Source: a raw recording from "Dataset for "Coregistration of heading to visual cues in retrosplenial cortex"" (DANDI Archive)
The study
The authors image calcium activity in posterior dysgranular retrosplenial cortex of awake, head-fixed mice in a round, air-floated chamber with visual cues on its wall, asking how this cortex aligns the sense of heading with visual landmarks.

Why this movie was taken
The collection samples neuronal activity while heading relative to the wall changes. Here a motor turns wall and floor around male mouse SKKS088; the wall pattern (stars and bars) repeats every 180 degrees. This is the first rotation block, lit according to the protocol. Excitatory neurons express GCaMP6s (Slc17a7-Cre transgenic), brighter when calcium rises from firing. One grey two-photon fluorescence panel, 1.36 µm per pixel (about 650 µm across), 150 frames, 0.4 s apart, 0 to 59.6 s (timed at 10 raw frames/s as in the paper; the file states about 20). Rotation runs throughout: heading starts at 269 degrees and full turns back to it are completed at 12.7, 25.5, 38.6 and 52.1 s; cue positions were not recorded. Each frame averages 4 raw frames, lightly smoothed, with fixed contrast. Sideways motion was corrected; focus shifts remain and bleaching is uncorrected. The picture may be rotated or mirrored.

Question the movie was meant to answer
Does the activity of individual neurons vary with heading relative to the chamber as it turns, and if so, how?

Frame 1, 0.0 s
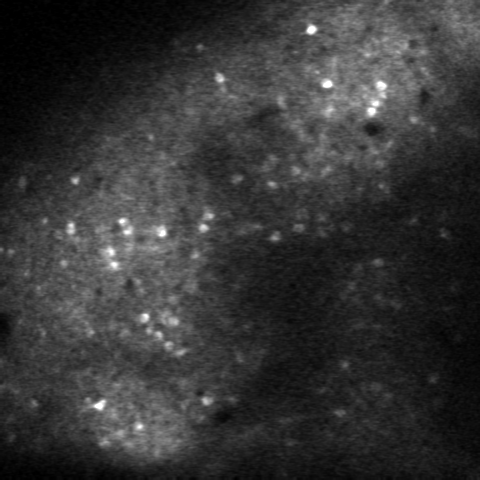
The tissue is posterior dysgranular retrosplenial cortex, where visual input meets head-direction signals from the anterior thalamus and related areas. The labelled cells are excitatory neurons. Spikes admit calcium, which brightens GCaMP6s within a few hundred milliseconds and fades over a second or more, so neighbouring headings will smear together.

The mouse's head is fixed while wall and floor turn, so heading changes without the vestibular signals of a real head turn. Vision, and possibly the moving floor underfoot, must supply the information. A turn takes about 13 s, roughly 11 degrees per frame. Because the wall repeats every 180 degrees, a neuron driven by the cues alone should fire twice per turn, about 6.5 s apart; one holding a unique heading should fire once. Activity tied to running or arousal need not repeat at all.

At heading 269 degrees, a few dozen scattered somata stand out from diffuse neuropil, brightest in an upper group and a left-hand group, while most neurons are probably dim and unresolved. That suggests sparse activity, but one frame cannot separate firing from high resting fluorescence or indicator level. Small dark holes are probably vessels in cross-section; the broad dark zones probably reflect overlying vessels or uneven illumination and depth, so dimness there does not mean silence.

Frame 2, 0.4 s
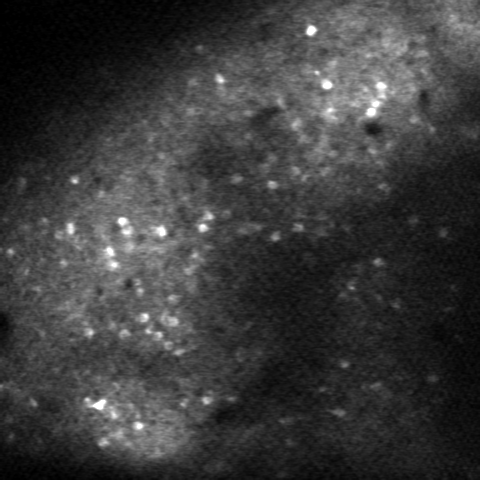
The same neurons dominate as the chamber turns through roughly 11 degrees: the brightest somata in the upper and left-hand groups keep almost the same brightness. This persistence says little about tuning, because GCaMP6s outlasts a 0.4 s interval, so a cell that has just fired, one still firing and one with high resting fluorescence would all look alike.

Several dim somata, scattered from the upper cortex to the lower left, become slightly more distinct, while a few others fade. A spike burst could brighten GCaMP6s this fast, but so many small changes in both directions, together with a crisper edge on the dark, probably vascular gap among the upper cells, fit a slight focus shift that brings different cell bodies into the plane. I would therefore not call any of them a heading response yet. A tuned neuron should rise clearly above its neighbours and do so again near the same heading, about 13 s later.

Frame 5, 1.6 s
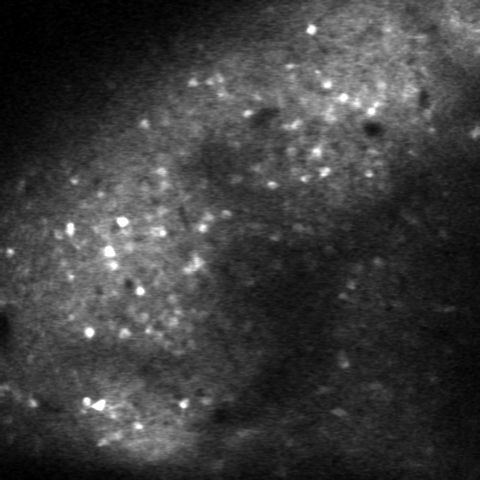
Labelled neurons brighten across the cortex while a different set comes to dominate, after about 34 degrees of further turning. About twice as many somata gain as lose brightness, and the neuropil brightens with them, so a shared rise in firing probably contributes, whether from vision, running or arousal.

A depth shift acts at the same time. Several somata below and beside the dark gap in the upper group emerge step by step, while others in the upper and left-hand groups and along the central dark zone fade into neuropil. The fine texture of the neuropil changes, and a thin dark line, probably a small vessel, appears beside the left-hand group. Firing would not reveal a vessel, so this supports the shift suspected earlier.

One soma low in the left-hand group brightens sharply by 1.2 s and stays bright, as a spike burst would make it, though a cell entering the plane could look the same. It and the newly bright upper cells are candidates only; recurrence near this heading, at about 14 s, would argue for tuning if the depth is comparable.

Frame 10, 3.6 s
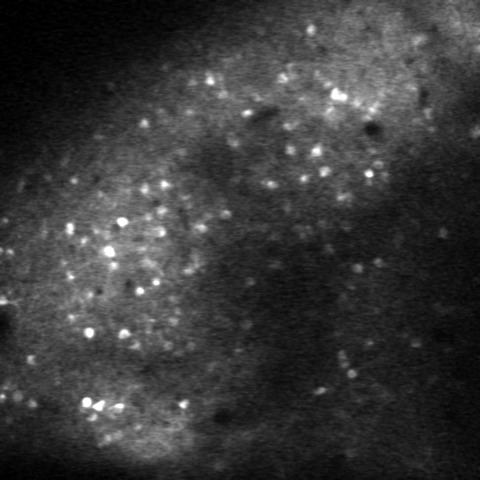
Most of the turnover over these 56 degrees or so still looks like focus drift. Faint somata surface in the dim zone opposite the left-hand group, and a branching neurite comes into view at the left-hand group's outer edge. A second small dark hole also sharpens among the left-hand cells, which firing cannot explain.

Two changes look more like calcium. A soma in the upper left-hand group jumps at 2.0 s, then fades by 3.6 s, the fast rise and slower decay expected of GCaMP6s after a burst. Near the upper dark hole, a soma touching an already visible neighbour brightens abruptly at 3.2 s and stays bright, while that neighbour changes less. If cue-driven they should recur near 8.5 and 9.5 s, and if tuned to one heading only near 15 and 16 s.

Several of the brightest left-hand somata have barely dimmed through about 100 degrees, so sustained firing or high resting fluorescence is likelier than sharp tuning.

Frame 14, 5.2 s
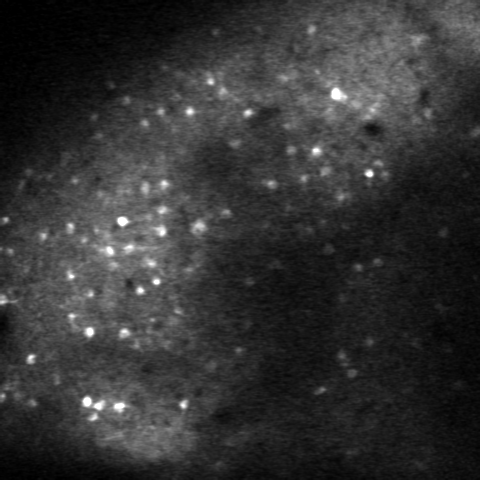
One neuron between the upper and left-hand groups probably fires over these 45 degrees or so of rotation: its soma climbs from faint at 3.6 s to bright by 4.8 s and stays bright, as GCaMP6s would if spikes kept adding calcium. Cue drive predicts a repeat near 11 s, and a single preferred heading only near 17 s.

Elsewhere more somata fade than brighten, from the upper group to the dim zone, and the neuropil dims with them. The dark holes keep their contrast, so calcium clearing after the earlier shared brightening is the likelier cause, although slow depth drift may still add to it. A soma at the inner edge of the left-hand group changes from a compact spot to a larger ring, probably because the plane now cuts through its nucleus, which largely excludes GCaMP6s.

In the touching pair near the upper hole, one soma stays bright as the other dims, a contrast that favours separate activity. One of the persistently bright left-hand cells has also dimmed, so not all of them are steady.

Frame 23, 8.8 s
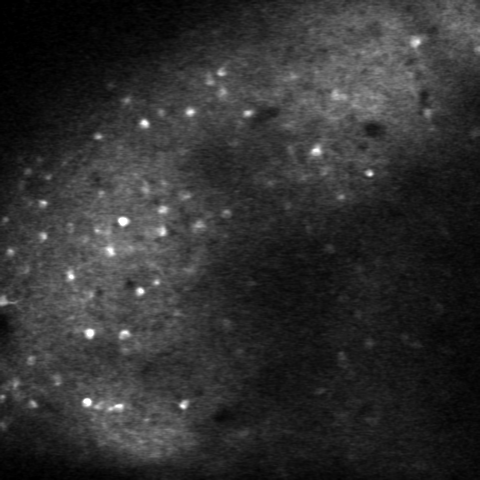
Across about 100 degrees of rotation, one neuron at the inner side of the left-hand group probably fires a burst: its soma brightens by 5.6 s, stays bright to 7.6 s, then fades by 8.8 s while its brightest neighbour holds steady. It does not dip at 6.4 s, when widely separated somata dim and then recover together, as a brief focus excursion would make them. Cue drive predicts a repeat near 12 s, a single preferred heading one near 18 s.

The bright upper soma, apparently the surviving member of the touching pair, fades gradually from 5.6 to 8.0 s. That resembles calcium clearance after firing stops, though focus could contribute.

At 8.0 s, three faint somata along the outer margin brighten abruptly and remain visible. Shared drive is possible, but local focus change is not excluded: dark holes sharpen while dim-zone somata fade. With less than one turn complete, none of these responses can yet be assigned to heading.

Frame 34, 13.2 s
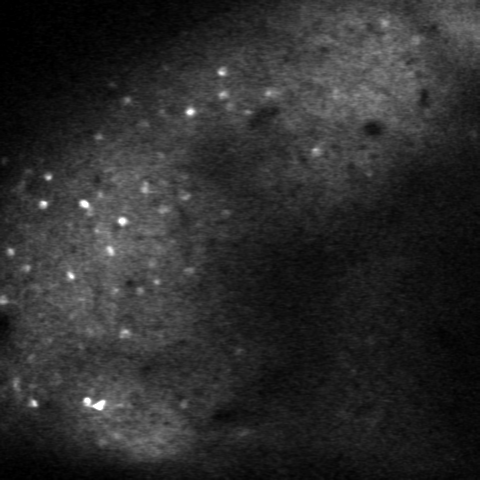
Two left-hand neurons probably fire strongly as the chamber completes its first turn at 12.7 s. At the bottom of the group, a soma beside a persistently bright one climbs from faint at 9.6 s to very bright by 12.4 s, while its neighbour does not brighten. Spikes adding calcium faster than it clears would do this, and a focus shift should change both. Higher up, a soma invisible at 11.6 s is bright by 12.4 s beside a nearly steady cell. For both, cue drive predicts a repeat near 19 s, a single heading one near 25 s.

Near the small dark hole, one soma fades by 10.4 s while its neighbour peaks at 11.2 to 11.6 s, suggesting separate activity. Another lower soma fades gradually, consistent with calcium clearance.

The inner left-hand candidate shows no clear repeat near 12 s, weakening cue-only drive. The dark holes and neuropil texture now hold steady, so this miss is more likely real than hidden by focus. The branching process at the outer edge brightens near 10 s and then fades over seconds, as calcium in a dendrite would.

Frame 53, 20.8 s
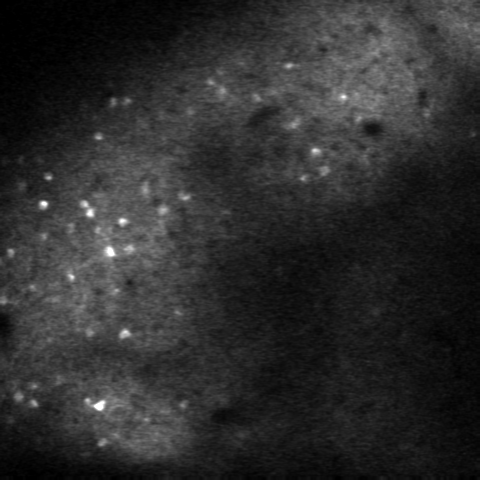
The neuron at the bottom of the left-hand group probably fires again, a little over half a turn after its first response. Its wedge-shaped soma dims from 13.2 to 16.8 s, as calcium clears, stays dim at 18.4 s, then brightens by 19.6 s and more by 20.8 s. Cue drive predicted a repeat near 19 s, so this favours it over a single heading, but one repeat is weak evidence. The touching neighbour fades, rebrightens to 18.4 s and then dims, so it is no steady control; with the surrounding texture unchanged, the two cells probably fire at different times.

Another left-hand soma appears abruptly by 15.6 s and fades over several seconds, like a burst. Cue drive predicts a repeat near 22 s, a single heading one near 28 s.

Separated left-hand and upper somata fade by 19.6 s and brighten together by 20.8 s, while the neuropil also brightens slightly and the dark holes stay as sharp. That fits a brief shared rise in firing better than a focus shift. Such network events could mask or mimic a single cell's tuning.

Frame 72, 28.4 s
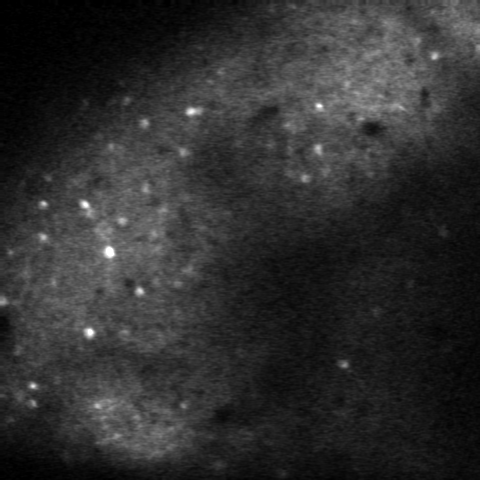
Several separated neurons switch on together at 27.6 to 28.4 s, probably a shared burst: left-hand somata, one at the inner end of the group near its centre especially, and one in the dim zone jump within about 0.8 s, with a modest rise in neuropil. A slight depth change may add to it, because the fine texture shifts a little and a few other cells, including a long-bright outer one, dim quickly, but the dark holes persist.

The neuron at the bottom of the left-hand group argues against a simple heading response. Its wedge-shaped soma dims slightly from 20.8 s, rebrightens at 22.4 to 22.8 s, roughly a quarter-turn after its previous rise, and then fades to dim by 27.2 s. It shows no new rise near 25 s, when both cue drive and a single preferred heading predicted one.

Between the upper and left-hand groups, a soma climbs from faint at 24.8 s to bright by 26.0 s and stays bright while many somata remain dim, as a burst would. Cue drive predicts a repeat near 32 s, a single heading one near 39 s.

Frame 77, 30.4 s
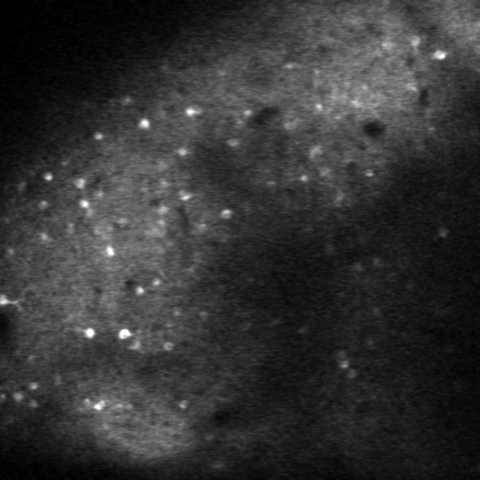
A growing set of neurons becomes active over these 56 degrees or so of rotation. From 29.2 s, somata emerge stepwise in the left-hand group, upper group and dim zone, over three times as many brightening as dimming, and the neuropil brightens with them. A focus shift should remove about as many cells as it adds, so shared firing, perhaps driven by vision, running or arousal, is the likelier cause. A small depth change may contribute, since a thin dark vessel-like line also clears. The branching process at the left-hand edge lights up with a soma beside it, as a calcium-filled dendrite would, while the brightest left-hand soma and an outer one fade.

The best single candidate is low in the left-hand group: a soma is faint at 28.8 s, bright by 29.6 s and stays bright, while a persistently bright neighbour barely changes. Cue drive predicts a repeat near 36 s, a single preferred heading one near 43 s. Because it joins a network-wide rise, a repeat would not by itself separate heading from shared state.

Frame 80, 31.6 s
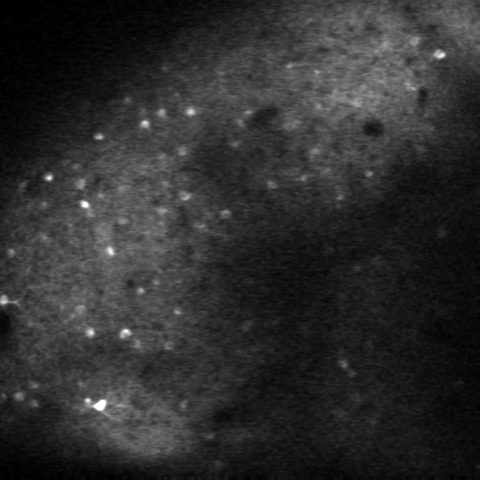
The neuron at the bottom of the left-hand group, the same wedge-shaped cell, probably fires a strong burst. Its soma has been brightening since 29.2 s, climbs stepwise from 30.4 s and saturates the display by 31.6 s, and thin processes beside it become visible, as when calcium fills soma and proximal dendrites. Many other somata dim meanwhile, so general brightening is unlikely. Saturation prevents ranking this burst against the equally saturated one in the opening seconds.

This rise comes about one and a half turns after the one near 12 s and about one turn after the one that began near 19 s. That alone would fit cue drive, but the extra rise at 22.4 s and the absent one near 25 s mean any such drive is unreliable. Cue drive predicts a repeat near 38 s, while a repeat only near 44 s would favour one heading.

Two bright lower left-hand somata fade together, as calcium clearing after the shared activity would make them, while a soma appears among the upper outer cells by 30.8 s.

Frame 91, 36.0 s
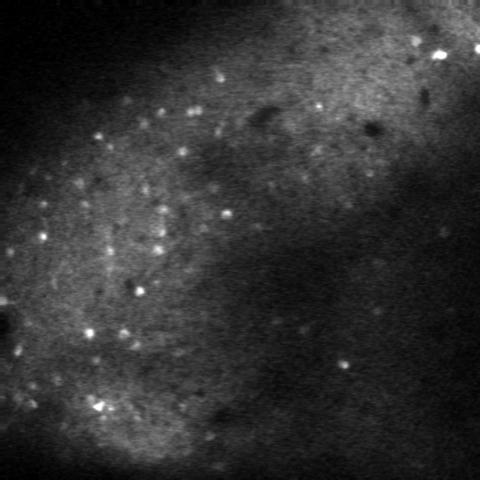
Two neighbouring neurons at the outer edge of the left-hand group probably fire in sequence during these 125 degrees or so of rotation. One soma is faint at 33.2 s, bright at 33.6 s and fading by 35.2 s; the other emerges by 34.4 s and peaks by 34.8 s. A single focus shift explains this order poorly. The second cell had also brightened at about 28 s, half a turn earlier. Cue drive predicts repeats near 40 and 41 s, a single heading near 46 and 47 s.

The wedge-shaped neuron stays saturated through 33.6 s, then its bright area shrinks with a small rebrightening at 35.2 s, consistent with calcium clearing between weak bursts.

Widely separated somata, including one in the dim zone and some in the upper group, are faint by 33.2 to 34.4 s and brighten together by 35.2 s, while few dim. The neuropil brightens too, so shared drive is likelier than returning focus. A lower left-hand soma also rebrightens by 36.0 s. It is the persistently bright member of the separated pair; its partner, which fired at 29.6 s, is still fading into a slow recovery, so the 36 s prediction is not yet met.

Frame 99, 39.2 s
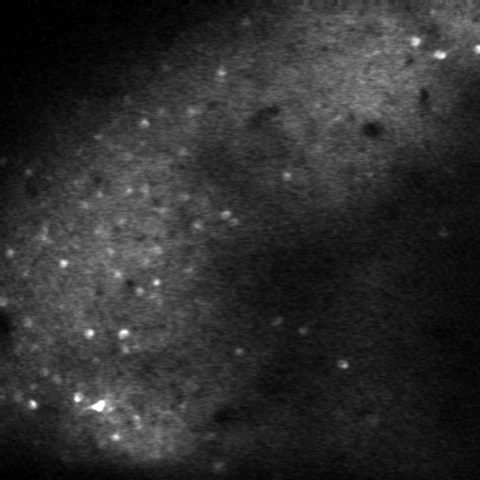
The wedge-shaped neuron at the bottom of the left-hand group probably fires again. Its soma shrinks to a small bright patch at 36.4 s, grows from 37.2 s and is saturated, with thin processes visible, by 38.0 s, near the 38 s repeat predicted by cue drive. Its rises so far, near 12, 19, 22, 31 and 37 s, are separated by about a quarter to two-thirds of a turn, so irregular bursting explains them as well as cue drive does. A soma beside it brightens steeply by 37.6 s.

Higher up, the member of the separated pair that fired at 29.6 s climbs from dim at 36.4 s to very bright by 38.0 s, then begins fading while its neighbour declines, fitting a burst. This is about 0.6 of a turn after its last onset, slightly late for cue drive, which now predicts a repeat near 44 s.

Beside the small dark hole, one soma fades as its neighbour appears at 37.2 s. The same two positions exchanged near this heading two turns earlier, at 10.4 to 11.6 s.

Many scattered left-hand and upper somata fade while others surface by 39.2 s. Most fade gradually, as calcium clears, though the neuropil texture shifts slightly at the end, so a small depth change may contribute.

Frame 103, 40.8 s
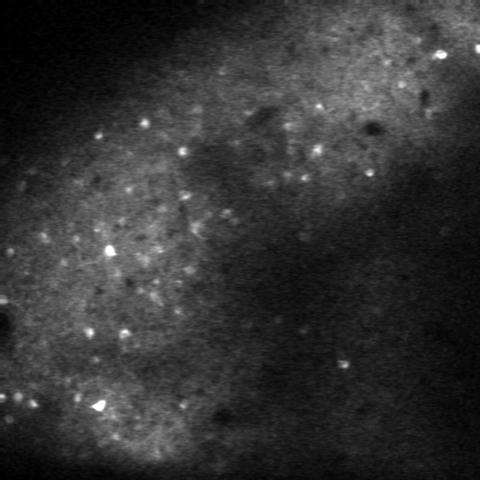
A wave of shared activity spreads through labelled neurons during these 43 degrees or so of rotation, about half a turn after the last one near 35 s. Around the central dark zone many somata and a branched process emerge together by 40.8 s, nearly five times as many cells brightening as dimming, and the neuropil brightens with them. One upper soma loses most of its brightness between 39.2 and 40.0 s, so a brief depth shift may add to the turnover.

One left-hand neuron stands out: its soma is still dim at 40.4 s and saturated by 40.8 s, a strong burst far steeper than its neighbours' rises. The soma at this place also jumped at 27.6 s, close to the same heading one turn earlier. Cue drive predicts a repeat near 47 s, a single heading one near 54 s.

Of the outer-edge pair that fired in sequence at 33.6 and 34.8 s, the first stays dark and the second is only moderately bright by 40.8 s, so the sequence has not repeated. The wedge-shaped neuron stays saturated while its thin processes fade, consistent with calcium clearing there first.

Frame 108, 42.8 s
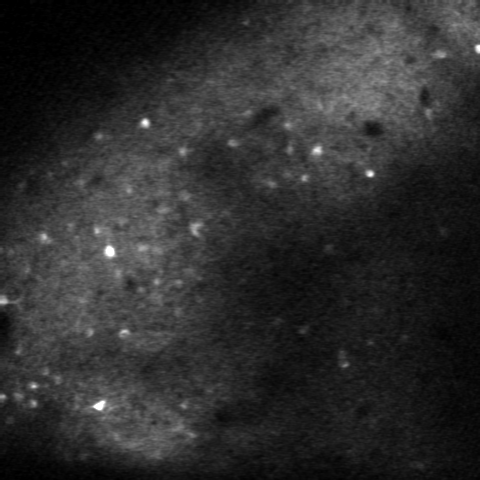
The shared activity now subsides over about 53 degrees of rotation: most changing somata dim, and they do so step by step as calcium clears rather than vanishing. The neuron that probably burst at 40.8 s stays saturated while smaller somata around it fade. GCaMP6s clears slowly, so one burst or continued spiking would both explain this. The wedge-shaped neuron's bright area shrinks slightly, consistent with calcium clearing.

A few cells run against the trend. The second outer-edge neuron of the earlier sequence brightens at 41.2 s, about half a turn after its rise at 34.4 to 34.8 s, which itself followed one near 28 s by half a turn. That spacing is what cue drive predicts, and makes this the best candidate so far. A forked process sharpens at the left-hand edge, as calcium entering a dendrite would make it, and a soma low in that group appears by 41.6 s. In the dim zone, a second faint soma emerges beside the first.

The dark holes keep their contrast and the neuropil texture is steady, so focus drift is unlikely to explain the general fading.

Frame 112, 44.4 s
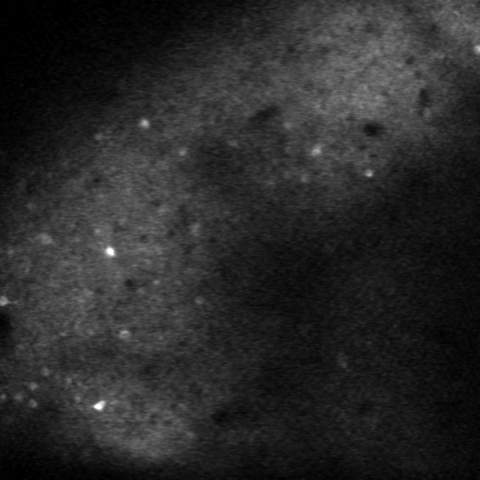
Labelled neurons fall quiet across the cortex over about 43 degrees of rotation, from the left-hand and upper groups to the pair in the dim zone. Almost every changing soma dims, gradually, and the neuropil has lost about a fifth of its brightness since 41.2 s. The dark holes and small dark spots stay put and keep their contrast, so a shared drop in firing, with calcium clearing, is likelier than a depth shift. The small spots simply stand out more as bright somata and fine processes fade around them.

The neuron that probably burst at 40.8 s keeps a bright core while its bright area shrinks, consistent with calcium clearance. The wedge-shaped neuron also shrinks slightly and shows no new rise by 44.4 s, although cue drive predicted one near 44 s. That weakens regular half-turn firing in this cell.

Against this trend, one soma at the inner edge of the left-hand group appears by 44.0 s and weakens slightly, as a small burst would make it. Cue drive predicts a repeat near 51 s, a single heading one near 57 s.

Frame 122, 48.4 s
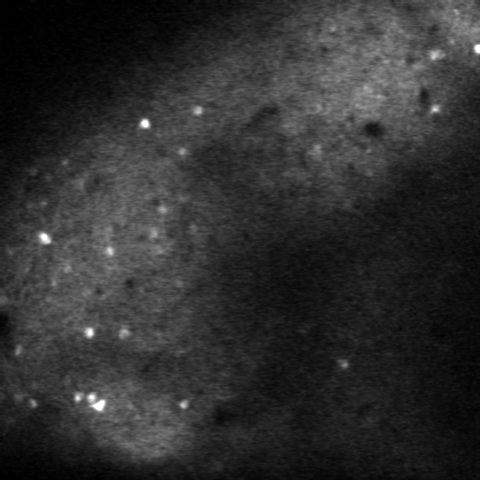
Neurons at the bottom of the left-hand group probably fire in sequence over about 107 degrees of rotation. A soma beside the wedge-shaped neuron appears by 45.6 s, peaks at 46.4 s and dims by 48.4 s, fitting a burst and clearance. It also burst near 38 s, at a different heading. The wedge-shaped neuron expands more slowly, from 46.4 to 47.2 s, and stays saturated. This rise is over 2 s later than cue drive predicted, which suggests irregular bursting rather than fixed heading tuning.

The neuron that burst at 40.8 s fades steadily to 47.2 s, then partly rebrightens by 48.0 s, about half a turn after its burst; the rise is modest. At the outer edge, two touching somata act separately: one brightens at 45.2 s, and the other, the second cell of the earlier sequence, brightens steeply at 48.0 to 48.4 s. That is again half a turn after its 41.2 s rise, a fourth evenly spaced response that favours cue drive in this cell.

At 48.4 s, scattered left-hand, upper and dim-zone somata brighten together while few dim. Shared drive is likelier than returning focus, and may carry the outer-edge cell with it.

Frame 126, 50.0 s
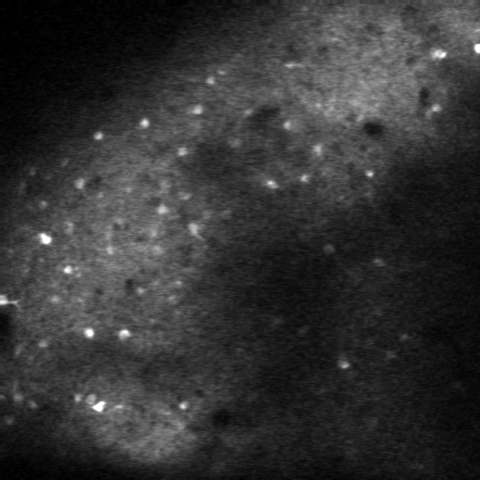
Shared activity sweeps through the labelled neurons again over about 43 degrees of rotation, roughly half a turn after the wave at 40.8 s. Somata emerge stepwise in the left-hand and upper groups and, by 50.0 s, in the dim zone; almost ten times as many brighten as dim, and the neuropil brightens by about a tenth. A shifted plane should lose as many cells as it gains, and the dark holes stay sharp, so firing is the likelier cause. The branching process at the left-hand edge lights up by 49.6 s, as calcium in a dendrite would. A central left-hand soma and a bright outer cell fade meanwhile.

Earlier waves, near 21, 28 to 30, 35 and 41 s, were also spaced by roughly half a turn. Vision of the repeating wall could pace them, but so could a slow rhythm of arousal or running.

Two left-hand neurons stand out. One climbs from faint at 48.4 s to bright by 49.2 s, showing a thin process, then dims slightly. Lower down, one of the separated pair brightens by 48.8 s while its partner barely changes. For both, cue drive predicts a repeat near 55 to 56 s. The wedge-shaped neuron stays saturated.

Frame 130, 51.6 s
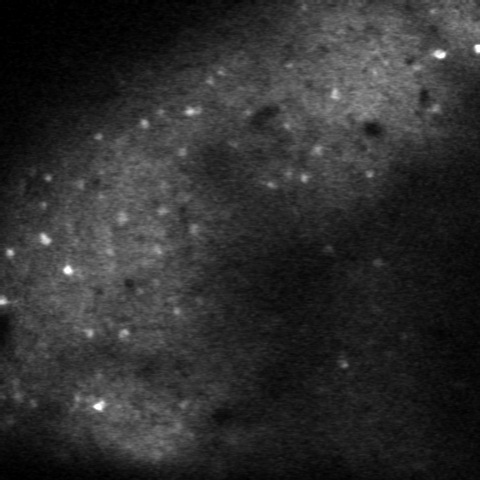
The shared activity fades over these 43 degrees or so of rotation, while one left-hand neuron probably fires again. It is the cell that rose at 48.8 s: its soma dims by 50.4 s, then brightens to saturation by 51.2 s and stays bright, while the neighbouring bright soma toward the outer edge dims. A fine process shows briefly beside it at 51.2 s, as calcium entering a proximal dendrite could produce. Two bursts within a quarter-turn argue against a narrow heading response in this cell.

An outer-edge soma emerges by 50.8 s and others in the left-hand and upper groups by 51.2 s. Meanwhile the separated lower pair, the dim-zone somata and the edge process fade gradually. Calcium clearing after the shared wave explains this decline; the neuropil dims with them and the dark holes hold their contrast, so a focus shift is less likely.

The wedge-shaped neuron shrinks as the cell beside it vanishes, and it shows no new rise near 51 s. Clearance fits, and the missing rise further weakens regular half-turn firing.

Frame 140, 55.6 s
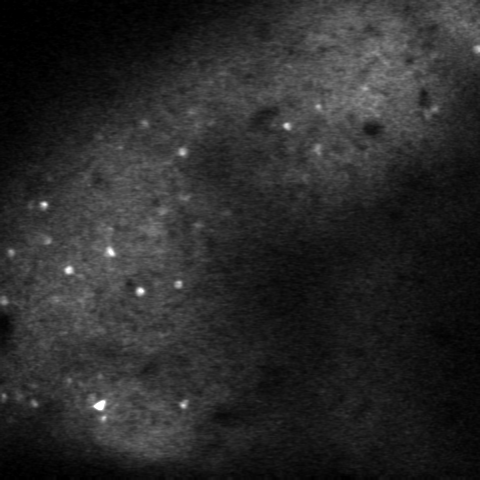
The wedge-shaped neuron probably fires again as the chamber passes the start of its fifth turn. Its soma is small at 51.6 s, expands by 52.4 s, with a fine process visible by 53.6 s, and stays saturated while most neighbours fade. Measured by heading, its onsets now fall near 0.9, 1.5, 1.8, 2.4, 2.9, 3.6 and 4.0 turns. They are spread through the half-turn cycle, so this cell bursts repeatedly without clear coupling to the wall.

The neuron that burst at 40.8 s rises again from 53.6 s to bright by 55.2 s, close to the repeat expected for one heading or for half-turns; it also rose one turn before 40.8 s. It rose between turns too, so half-turn coupling fits it better than a single heading. The cell that saturated at 51.2 s fades to 54.8 s, then rebrightens abruptly by 55.6 s, half a turn after its first rise near 49 s.

Other neurons emerge by 54.4 s, including two near the small dark hole and one beside the larger upper hole. The two near the small hole then differ, one staying bright while the other dims, as separate bursts would. The outer-edge cell with four evenly spaced rises stays dim, missing this half-turn, and the separated lower pair shows no return.

